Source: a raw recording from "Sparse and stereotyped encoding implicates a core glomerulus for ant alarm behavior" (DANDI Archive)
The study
The authors use two-photon calcium imaging in living clonal raider ants (Ooceraea biroi) to ask how alarm pheromones and other odours are represented across the glomeruli of the antennal lobe, the brain's first smell centre, and how alike this is between individuals.

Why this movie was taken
It is one of many recordings, each with one alarm pheromone, general odorant or paraffin oil control; this ant belongs to the general odorant set. A 55-day-old adult worker (ObirOrco-QF2, 15xQUAS-GCaMP6s, ie1-DsRed) received 48% ethanol from 2.3 to 7.3 s. GCaMP6s in olfactory sensory neuron axons brightens as calcium rises. Right antennal lobe; up is lateral, right is anterior, though the picture may be rotated or mirrored. Left panel: fluorescence, dim planes brightened. Right panel: rise over the first two volumes, black 0% or less to white +163%; falls are not shown. Both are maximum projections of 8 of 33 planes (35-140 µm deep, 15 µm apart), so depths overlap. 40 volumes, about 1.2 s apart, 0 to 47.18 s; 0.385 µm per pixel. Sideways shifts were cancelled per plane; depth drift and bleaching were not corrected, and movement can cause speckle, patches or bright edges on the right. Nobody chose this recording for what it shows, so it may be uneventful.

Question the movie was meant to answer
Does calcium in the antennal lobe change when ethanol is given, and if so where, when and for how long?

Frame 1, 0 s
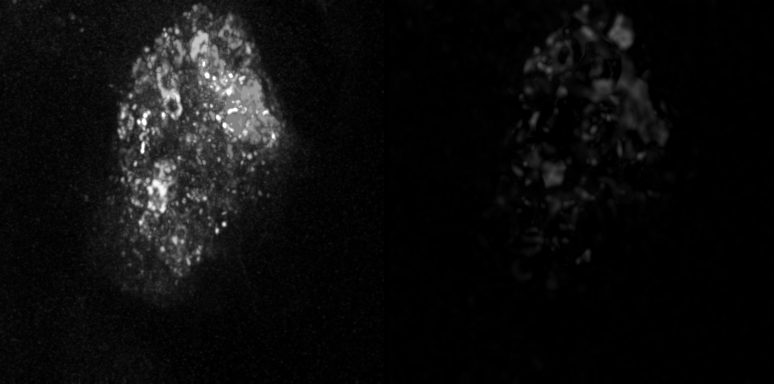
This is the antennal lobe of a living ant, where olfactory sensory neurons from the antenna deliver their signals to the brain. From other work, neurons sharing a receptor converge on the same glomerulus, a small knot of synapses, and the clonal raider ant has roughly 500 of them. Odour-gated receptors, built with the co-receptor Orco, depolarise the neurons; spikes reach the axon terminals, calcium channels open and transmitter passes to projection neurons and local interneurons. GCaMP6s sits only in the Orco-expressing axons, so it reports this input, not the lobe's output. Ethanol vapour will test which inputs, if any, a small general odorant recruits.

At 0 s the lobe is unstimulated, with odour still 2.3 s away. Labelled axons fill the lobe as packed, rounded glomerular patches, one with a bright rim around a dark core, as expected if terminals gather in its outer layer. A smoother bright area anteriorly may be dense axons or terminals. Resting brightness reflects indicator amount as well as calcium, and the bright specks may be indicator accumulations. The faint rises scattered across the lobe cannot be ethanol responses: this volume is half of its own baseline, so they show differences from the next volume, through spontaneous activity, slight movement or early bleaching.

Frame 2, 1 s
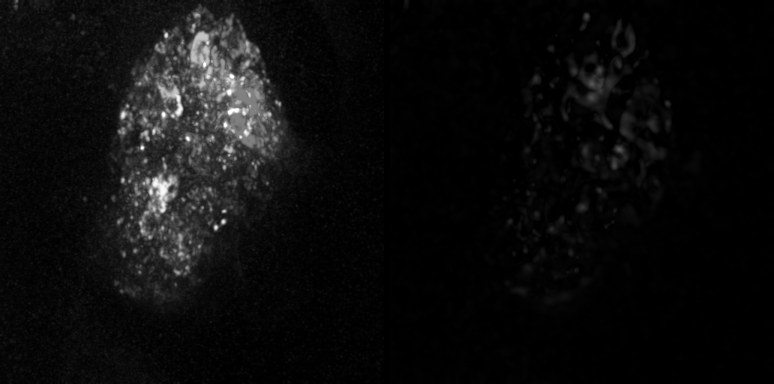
The antennal lobe is still at rest, with ethanol more than a second away, so nothing here can be an odour response. The lobe has probably moved in depth, from breathing, haemolymph pumping or muscle activity, so each plane now cuts different tissue. The hollow glomerulus has become a one-sided rim with a filled patch beside it, axonal specks have vanished or appeared, and the medial end shows more labelled tissue. Spontaneous calcium should change the brightness of terminals without redrawing their anatomy. The weak rises also follow arcs and edges, as displacement would produce, though some spontaneous firing cannot be excluded.

Since these two volumes are the baseline, later rises could partly reflect this mismatch; a convincing response should fill a glomerulus and follow odour timing. The smooth anterior area that I read as dense axons has flat, uniform patches, probably signal clipped at its ceiling, which could hide calcium rises there.

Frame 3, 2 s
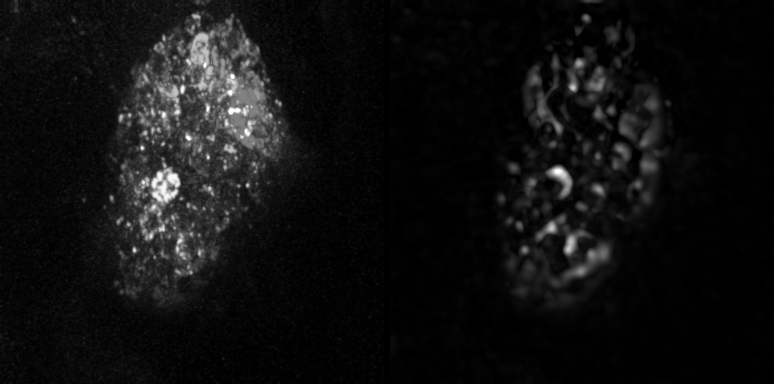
The antennal lobe has moved further in depth just as ethanol delivery begins. This volume starts at about 2.4 s, so its scan may catch the first moments of odour, but vapour must still reach the antenna and GCaMP6s takes time to brighten. A very early calcium signal is therefore possible, though displacement explains most of what shows. The mid-lobe glomerulus, an irregular patch before, is now a compact rosette of bright terminals around a darker core, while a bright rim farther lateral has gone and a ring has appeared near the medial end.

The rises are much stronger than during baseline, yet they form a crescent on one side of the rosette, thin branching bands and strips along the anterior and medial borders. Calcium entering terminals should brighten a glomerulus in place, without redrawing its outline. Possibly the ant flinched at the change in airflow, but movement began before the odour. The rosette is worth following: a true response should persist once the tissue settles.

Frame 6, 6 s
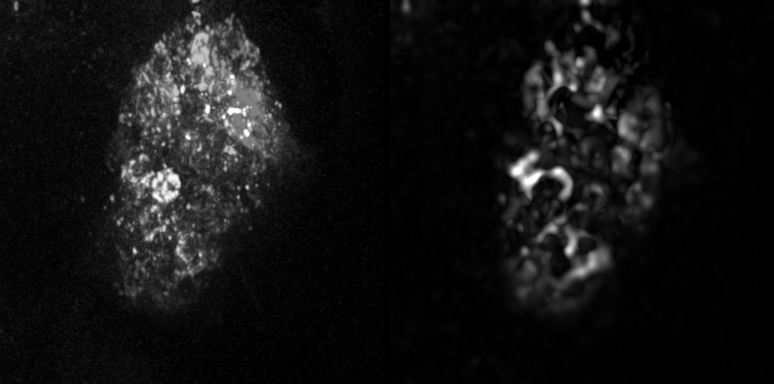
Ethanol is probably now recruiting sensory input in a small part of the lobe. The lobe had settled, changing little from 2 to 4 s, until axon terminals just posterior and slightly lateral to the rosette brightened by about three quarters at 5 s and doubled by 6 s, with odour still on. They fill a rounded, thick-rimmed patch about 11 µm across, perhaps one or two glomeruli, where only dim specks lay before. The delay of one to two volumes fits vapour travel, receptor depolarisation, calcium entry and slow GCaMP6s. The likely source is neurons whose Orco-containing receptors detect ethanol, converging there.

The rosette beside it barely changes, and its crescent keeps its shape, so that crescent looks like baseline mismatch; persistence, my earlier test, cannot by itself identify a response. At 5 s the surrounding anatomy is almost the same as at 2 to 4 s, which makes drift a poor explanation for the new patch. The lobe's lateral end also brightens, by about 18% at 5 s and 28% at 6 s, spread over many terminals, so ethanol may be recruiting a weaker, broader input there too. Growth around a medial ring and in a compact spot beside the smooth anterior area starts only at 6 s, when specks shift slightly, so movement may contribute to those.

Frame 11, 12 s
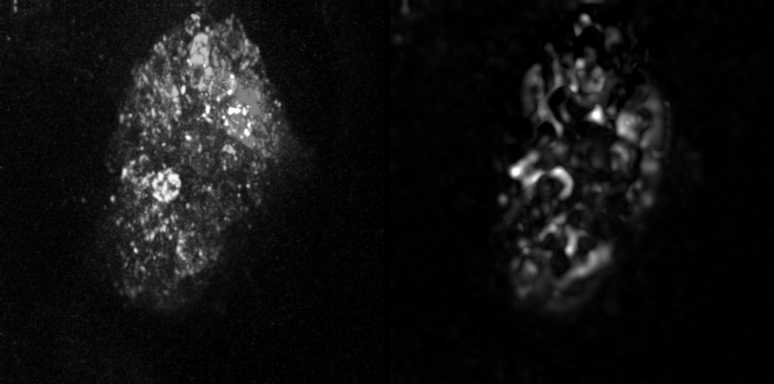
Sensory input is subsiding, as expected when ethanol leaves the antenna. The patch beside the rosette holds about twice its earlier brightness through about 8 s, just after delivery ends at 7.3 s, then dims and has lost nearly a third of its gain by 12 s, while the rosette and its crescent stay nearly unchanged. The lobe's lateral end follows the same schedule more quickly, staying near 30% above its earlier level until 8 s and falling to about 9% by 12 s. Local rises and falls tracking the odour, beside stable anatomy, favour calcium over drift and strengthen my ethanol interpretation. The gradual fall probably combines lingering vapour, slowing receptor firing, calcium removal from terminals and slow GCaMP6s unbinding.

The fading within the patch is uneven. Its lateral rim dims clearly, but its posterior end, which reached nearly three times its earlier brightness at 8 s, has lost only about a quarter of that gain. That end was little raised at this depth before 5 s, so slower recovery, perhaps in a second glomerulus, is likelier than baseline mismatch. The medial ring's rises mostly predate 5 s and so are largely mismatch, though growth added at 6 s eases slightly. A rise in the smooth anterior area peaks near 11 s and weakens by 12 s, too late and brief to assign to ethanol.

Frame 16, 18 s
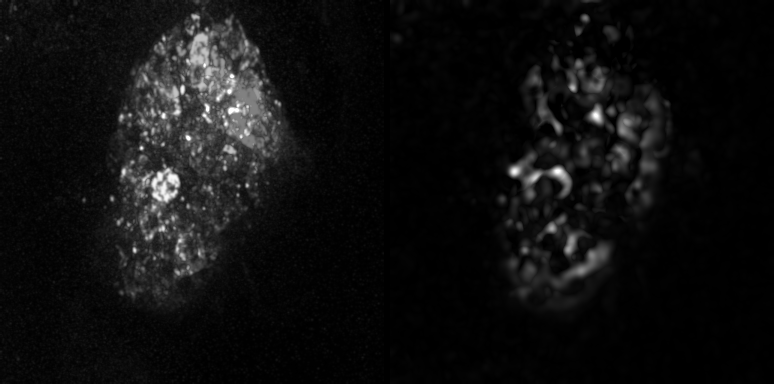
The ethanol-linked input is ending unevenly about 11 s after delivery stopped. The lobe's lateral end is back near its 2 to 4 s brightness by about 15 s. In the patch beside the rosette, the terminals forming its lateral rim keep dimming, quickly at first and then only slightly, to about 20% above that level, as would be expected once receptor firing has stopped and pumps and exchangers have cleared most of the calcium. The patch's posterior end, by contrast, is still more than twice as bright as before it responded, although the rosette and the lobe as a whole show no gain. Because those terminals were not raised at this same depth before 5 s, baseline mismatch cannot account for most of that plateau. Their calcium is probably clearing more slowly, or their neurons are still firing; in fruit flies, calcium in Orco-neuron axons can also outlast an odour (PMC5960692).

Weaker rises elsewhere, including the smooth anterior area and medial border, also fade modestly, so bleaching or slow drift may contribute to the patch's late decline. Faint patches between the rosette and the anterior border strengthen slightly around 16 to 17 s. They come too long after the odour to be assigned to ethanol, and probably reflect spontaneous activity or small tissue shifts.

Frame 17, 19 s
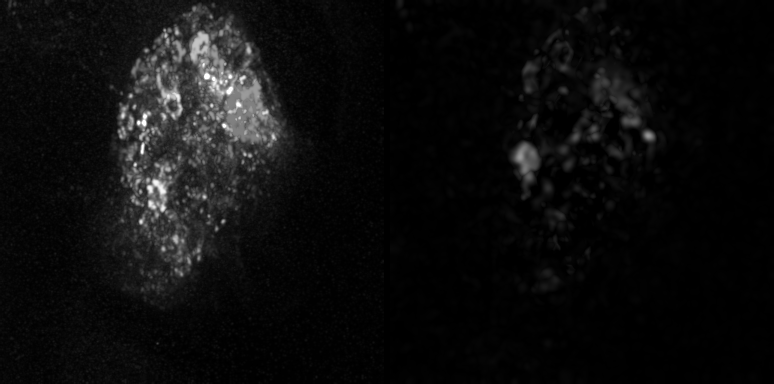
The antennal lobe has jumped in depth again, apparently back towards its baseline position. The rosette gives way to an irregular bright patch, and a bright rim around a dark core reappears farther lateral, much as in the first volumes. Calcium cannot rearrange anatomy like this within one volume, so muscle contraction or a shift of haemolymph probably moved the brain. The rosette's crescent and the medial bands nearly vanish, strong support for reading them as baseline mismatch.

With that mismatch reduced, a compact, rounded rise remains posterior and slightly lateral to the former rosette, within the ethanol-linked patch. Terminals there are about 17% brighter than in the first volume, which lay at almost this depth, although the lobe as a whole is slightly dimmer. Calcium is therefore probably still raised in an ethanol-recruited glomerulus about 12 s after delivery ended, as the bright posterior end at the other depth had suggested. Fresh spontaneous or movement-evoked firing, or imperfect realignment, could also explain it. The rise now covers the patch's lateral part rather than its posterior end, as a different cut through the same tissue could produce; its abrupt change of shape is no evidence of a new ethanol response.

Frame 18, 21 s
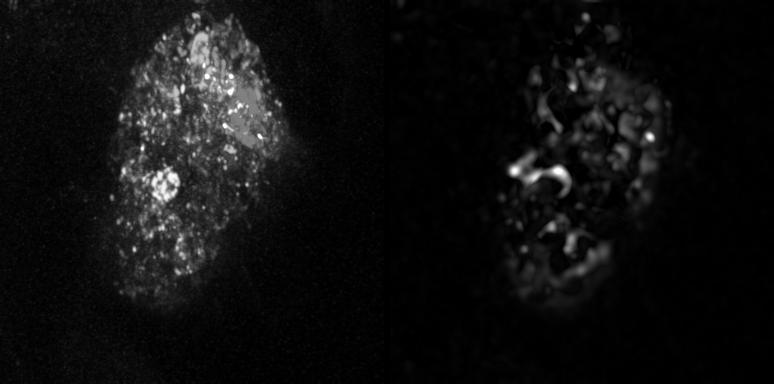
The antennal lobe has swung back close to the depth it held from 2 to 18 s, so its return towards the baseline position was a brief excursion. The compact rosette reappears where an irregular patch lay, and its crescent returns along with the branching bands at the lobe's anterior and medial borders. Their loss and recovery with the anatomy make displacement much likelier than a new burst of sensory input, about 13 s after ethanol ended. Switching between two similar positions suggests a muscle contracting and relaxing, perhaps in the gut or antennae, or a pulse of haemolymph.

The rounded rise posterior to the rosette is again a narrow, branched strip with a very bright end, joined to the crescent. The crescent is mismatch, but the strip can be judged against 2 to 4 s, when the lobe lay at a similar depth before the response. The strip's posterior end remains more than twice as bright as then, much as at 18 s, and the patch as a whole about 60% brighter. That supports calcium still being raised in the ethanol-recruited terminals on both sides of the excursion, although small changes cannot be trusted because the depth is not restored exactly.

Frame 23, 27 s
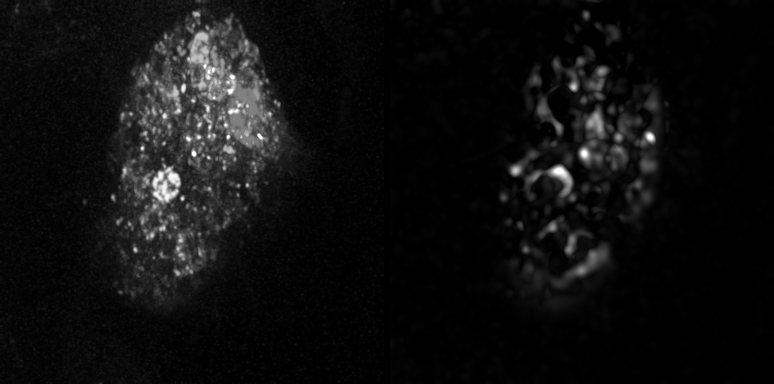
Calcium is still draining from the ethanol-recruited terminals, about 19 s after delivery ended, and the antennal lobe shows no new input that can be tied to the odour. The bright posterior end of the strip beside the rosette falls from more than twice its pre-response brightness at 21 s to about 75 to 90% above it from 23 s, while the rest of the patch dims towards its earlier level. Slow clearance from one group of terminals fits best; tissue settling after its excursion may contribute, though the crescent stays strong.

Between the rosette and the anterior border, rounded patches appear by 22 s, and one edge grows steadily into a bright spot by 27 s. This is where faint rises began at 16 to 17 s. Bright specks emerge in the axons there over the same seconds, and the rosette gains a faint rim opposite its crescent. Such gradual changes at several sites suggest slow depth drift bringing different terminals into the planes. Spontaneous firing in one or two glomeruli remains possible, especially as the patches are glomerulus-sized; a later fall with unchanged specks would favour it.

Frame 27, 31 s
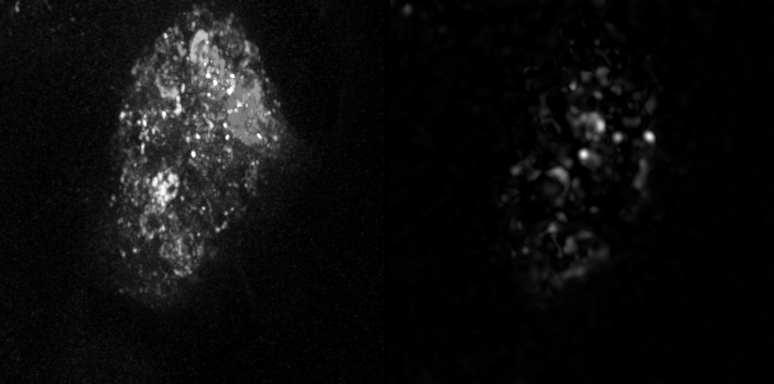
The antennal lobe holds its depth through 30 s, then shifts within one volume, probably part of the way back towards its baseline position as muscle or haemolymph moves the brain. Before the shift, calcium in the ethanol-recruited terminals dwindles further: the posterior end of the strip is about 40% above its pre-response level by 30 s, roughly 23 s after delivery ended. By 31 s the compact rosette becomes a looser, irregular cluster, while the crescent, the medial bands and much of the anterior border rise weaken together. Axon terminals across so many glomeruli would hardly lose calcium in step as their anatomy changes, so reduced baseline mismatch explains the fall better.

Beside the rosette, where the rounded rise stood at 19 s, only weak spots remain after the shift. That fits residual calcium having nearly cleared, but the depths may not match well enough to decide.

The glomerulus-sized patch and bright spots between the rosette and anterior border largely survive. The sharpest spots coincide with compact axonal specks, favouring displaced, indicator-rich material; sustained spontaneous activity remains possible in the broader patch. Neither follows ethanol's timing.

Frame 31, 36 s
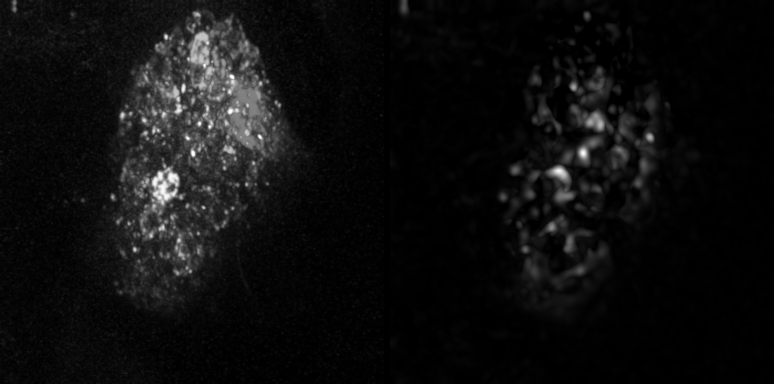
The antennal lobe is now rocking in depth almost from volume to volume, with no sensory input that can be tied to ethanol 24 to 29 s after delivery ended. The crescent beside the rosette and the medial bands nearly vanish by 33 s, return at 34 s, vanish at 35 s and return strongly at 36 s, as the rosette tightens again. Terminals across the lobe could not plausibly gain and lose calcium together this fast with GCaMP6s, so repeated muscle contractions or haemolymph pulses probably drive it.

The near-baseline volumes give a better test of the ethanol patch: only a weak smear remains there at 33 s and almost nothing at 35 s. That fits calcium having cleared since 19 s, if those depths match.

The patch and spots nearer the anterior border fade or change shape at 34 to 35 s and partly return at 36 s, which weakens the case for sustained spontaneous activity. A diffuse anterior-lateral rise at 34 to 35 s is unexplained, but too late to assign to ethanol.

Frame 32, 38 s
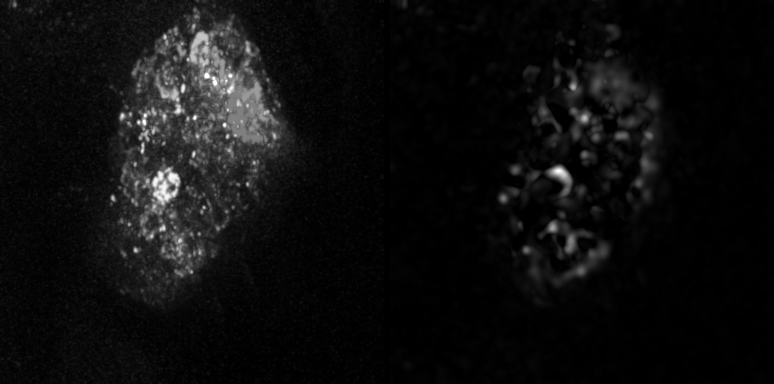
The antennal lobe keeps shifting in depth, but now unevenly, and no new input can be tied to ethanol about 30 s after delivery ended. The rosette stays compact and its crescent is as strong as before, yet the glomerulus-sized patch and bright spot between it and the anterior border have largely gone, and axonal specks across the lateral half are rearranged. I had said a fall with unchanged specks would favour spontaneous firing; a fall with changed specks favours displacement. Planes are scanned in turn, so a brief muscle contraction or haemolymph pulse could move some and spare others.

The diffuse anterior-lateral rise returns, partly beside the smooth area, which has lost many specks and looks flatter and broader. It lacks clear glomerular borders, so displaced, densely labelled tissue is likelier than selective receptor input, though spontaneous calcium remains possible. The ethanol patch posterior to the rosette shows only faint strands, giving no sign of renewed input there.

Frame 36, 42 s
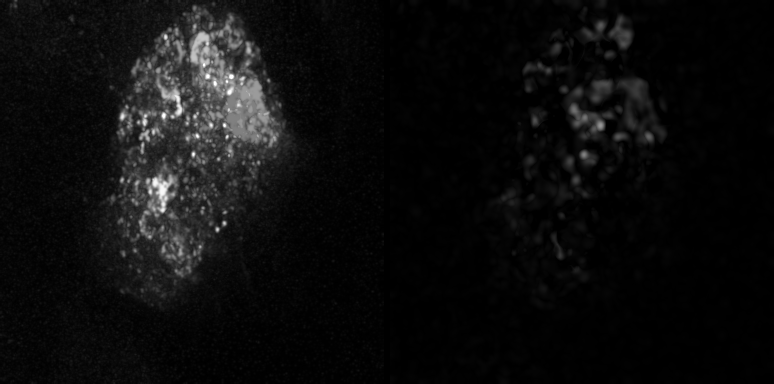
The antennal lobe goes on rocking in depth and then swings back close to its baseline position, with no new input that can be tied to ethanol. The crescent beside the rosette and the medial bands weaken at 40 s, rebound at 41 s and nearly vanish at 42 s, just as the compact rosette gives way to the irregular patch of the first volume. Repeated muscle contraction or haemolymph pulses remain the likeliest cause. The spot near the anterior border flashes at 39 and 41 s with a compact axonal speck, so it too is probably displaced material.

At 42 s the ethanol site is almost dark, about 35 s after delivery ended. With the near-empty volumes at 33 and 35 s, this supports calcium having cleared from those terminals.

Rises persist anteriorly and laterally, and some are now rounded and glomerulus-sized, so spontaneous firing there is somewhat more plausible than I allowed. Uneven displacement could still explain them, and their timing does not follow the odour.

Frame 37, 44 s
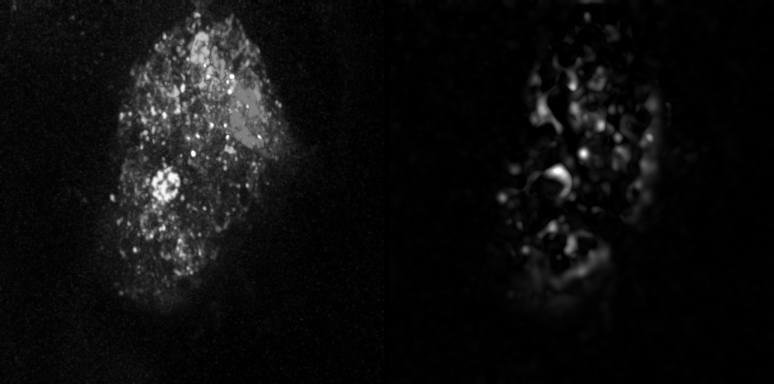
The antennal lobe has jumped away from its baseline position again within about one volume, some 36 s after ethanol ended, with no sign of renewed odour input. The irregular patch becomes the compact rosette, and its crescent, the medial bands and the anterior border strip return together, as at earlier shifts. Muscle contraction or a haemolymph pulse probably drives this, since sensory terminals could hardly gain calcium in exactly the shapes of displaced anatomy each time.

The broad rises in and beside the smooth anterior area largely break up with the move, so I gave spontaneous firing there slightly too much weight at 42 s. A few small spots between the rosette and the anterior border survive at both depths; the brightest coincides with a compact axonal speck, favouring indicator-rich material, though local calcium activity is not excluded.

At the ethanol site, only a thin strand joined to the crescent appears, not the thick-rimmed patch of 6 s. Those terminals show no second response.

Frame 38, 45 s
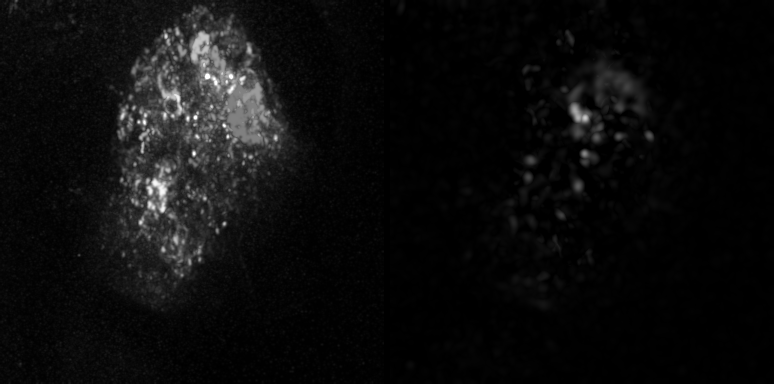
The antennal lobe has swung back close to its baseline position within about one volume, 38 s after ethanol ended. The compact rosette gives way to the irregular patch, and the bright rim around a dark core reappears farther lateral, as in the first volume and at 19 s. The crescent, medial bands and anterior border strip vanish together, again marking them as displacement, probably from muscle contraction or a haemolymph pulse.

This apparently good match tests the ethanol site again: only two small, weak spots remain near it, not the rounded, glomerulus-sized rise of 19 s, and the terminals are no brighter than in the first volume. That supports calcium having cleared from those terminals, although bleaching would also lower the signal.

The diffuse anterior-lateral rise returns. It has now come both near the baseline position, at 34 to 35 s, and well away from it, at 38 to 39 s, so being near baseline does not by itself explain it. It still lacks glomerular borders, and uneven displacement of densely labelled tissue remains a reasonable guess. Brighter rounded spots beside it have been strengthening since the late 20s at both positions; they could include spontaneous firing or accumulating indicator-rich material, but nothing follows the odour.

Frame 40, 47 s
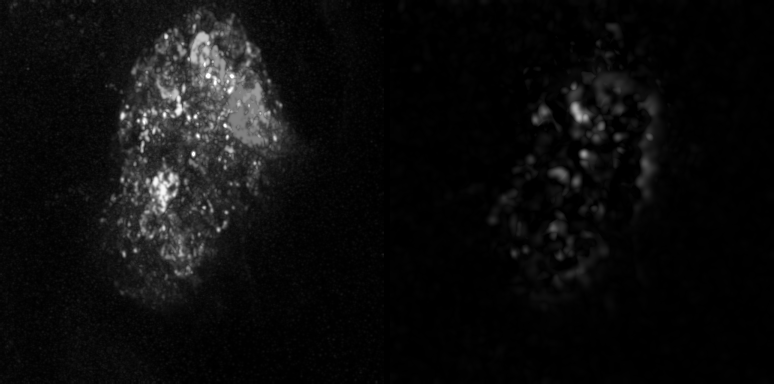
The antennal lobe stays near baseline depth at 46 s, then shifts again by 47 s. No sensory input can be tied to ethanol, which ended about 40 s earlier. The irregular patch tightens into a rosette, the lateral bright rim breaks up, and the anterior border strip returns with a weaker curved rise beside the rosette, probably from another muscle contraction or haemolymph pulse. Sharp spots peaking at 46 s coincide with axonal specks, so displaced indicator-rich material is likely.

The diffuse anterior-lateral rise vanishes at 46 s while the anatomy changes little, then partly returns after the shift. Its cause remains open.

The ethanol site shows only faint spots. Overall, two candidate responses stand out. One or two glomeruli beside the rosette doubled in brightness from about 5 s and faded after 8 s, with one end still raised at 27 to 30 s. The lobe's lateral end brightened by about 30% and recovered by about 15 s; in a second ethanol recording of this ant the lateral rise recurred but the patch did not. With no paraffin oil control and this much movement, ethanol remains the probable, not proven, cause of either.

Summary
Olfactory sensory neurons carry antennal signals to the lobe, where, from other work, axons sharing a receptor converge on one of about 500 glomeruli. Odour-driven spikes open calcium channels in their terminals, releasing transmitter. GCaMP6s in Orco-expressing axons reports this input, not the output of projection neurons.

The lobe moved in depth during baseline (0 to 1 s) and again near 2 s, as ethanol began, creating false rises such as the crescent beside the rosette-shaped glomerulus. It then held nearly still. From about 5 s, terminals posterior and slightly lateral to the rosette brightened as a thick-rimmed patch, doubled by 6 to 8 s and faded unevenly, while the rosette barely changed. The lateral end of the lobe brightened more weakly and broadly, by about 30%, and recovered by about 15 s. Ethanol receptor activation followed by calcium clearance is the probable cause. The patch's posterior end recovered slowest and was still raised at 27 to 30 s. After 31 s the lobe shifted repeatedly, probably driven by muscle or haemolymph. No later rise followed the odour.

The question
Probably yes. Compared with 2 to 4 s, at nearly the same depth, calcium rose in sensory terminals of one or two glomeruli beside the rosette from about 5 s, peaked at roughly +100% between 6 and 8 s, and was +72% at 12 s and +44% at 18 s. The posterior end peaked near +190% at 8 s and was still about +84% at 27 s and +40% at 30 s. Near-baseline volumes at 35, 42 and 45 s show little or nothing there. The lateral end rose by 18 to 31% from 5 to 8 s. In a second ethanol recording of this ant, that lateral rise recurred with similar size and timing, but the patch beside the rosette did not, perhaps because the planes lay at a different depth or because the patch is not a repeatable ethanol response. The crescent and medial bands came and went with the anatomy, so they mainly reflect displacement. A mismatched baseline, uncorrected depth, no paraffin oil control and clipped anterior signal leave weak, hidden or inhibitory responses undecided.

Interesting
First, terminals a few micrometres apart recovered at different speeds: the lateral rim lost half its gain by about 14 s, whereas the posterior end kept nearly half until 27 s, about 20 s after odour ended. They may belong to two glomeruli with different receptors, or differ in firing or calcium removal. In fruit flies, calcium in Orco-neuron axons can also outlast an odour (PMC5960692). I am moderately confident of the slow decay, which spans many volumes, but not of its cause. Repeated pulses with depth tracking, vapour measurement and antennal recordings would separate these.

Second, the lobe switched between similar depth positions, more often after 31 s. Muscle contraction or haemolymph pumping could drive this; a link to odour or arousal is a guess. I am confident of the displacement, not its cause. Filming antennae, gut and heart during ethanol and paraffin oil trials would test it.

Third, the rosette has bright terminals around a darker core, suggesting that sensory axons occupy its outer layer while other neurites fill the centre. It was bright from its first clear appearance and hardly changed with ethanol. I am moderately confident of the layering, less of its meaning, since brightness may reflect indicator amount. Co-staining axons, synapses and projection neurons, plus an odour panel, would test both.

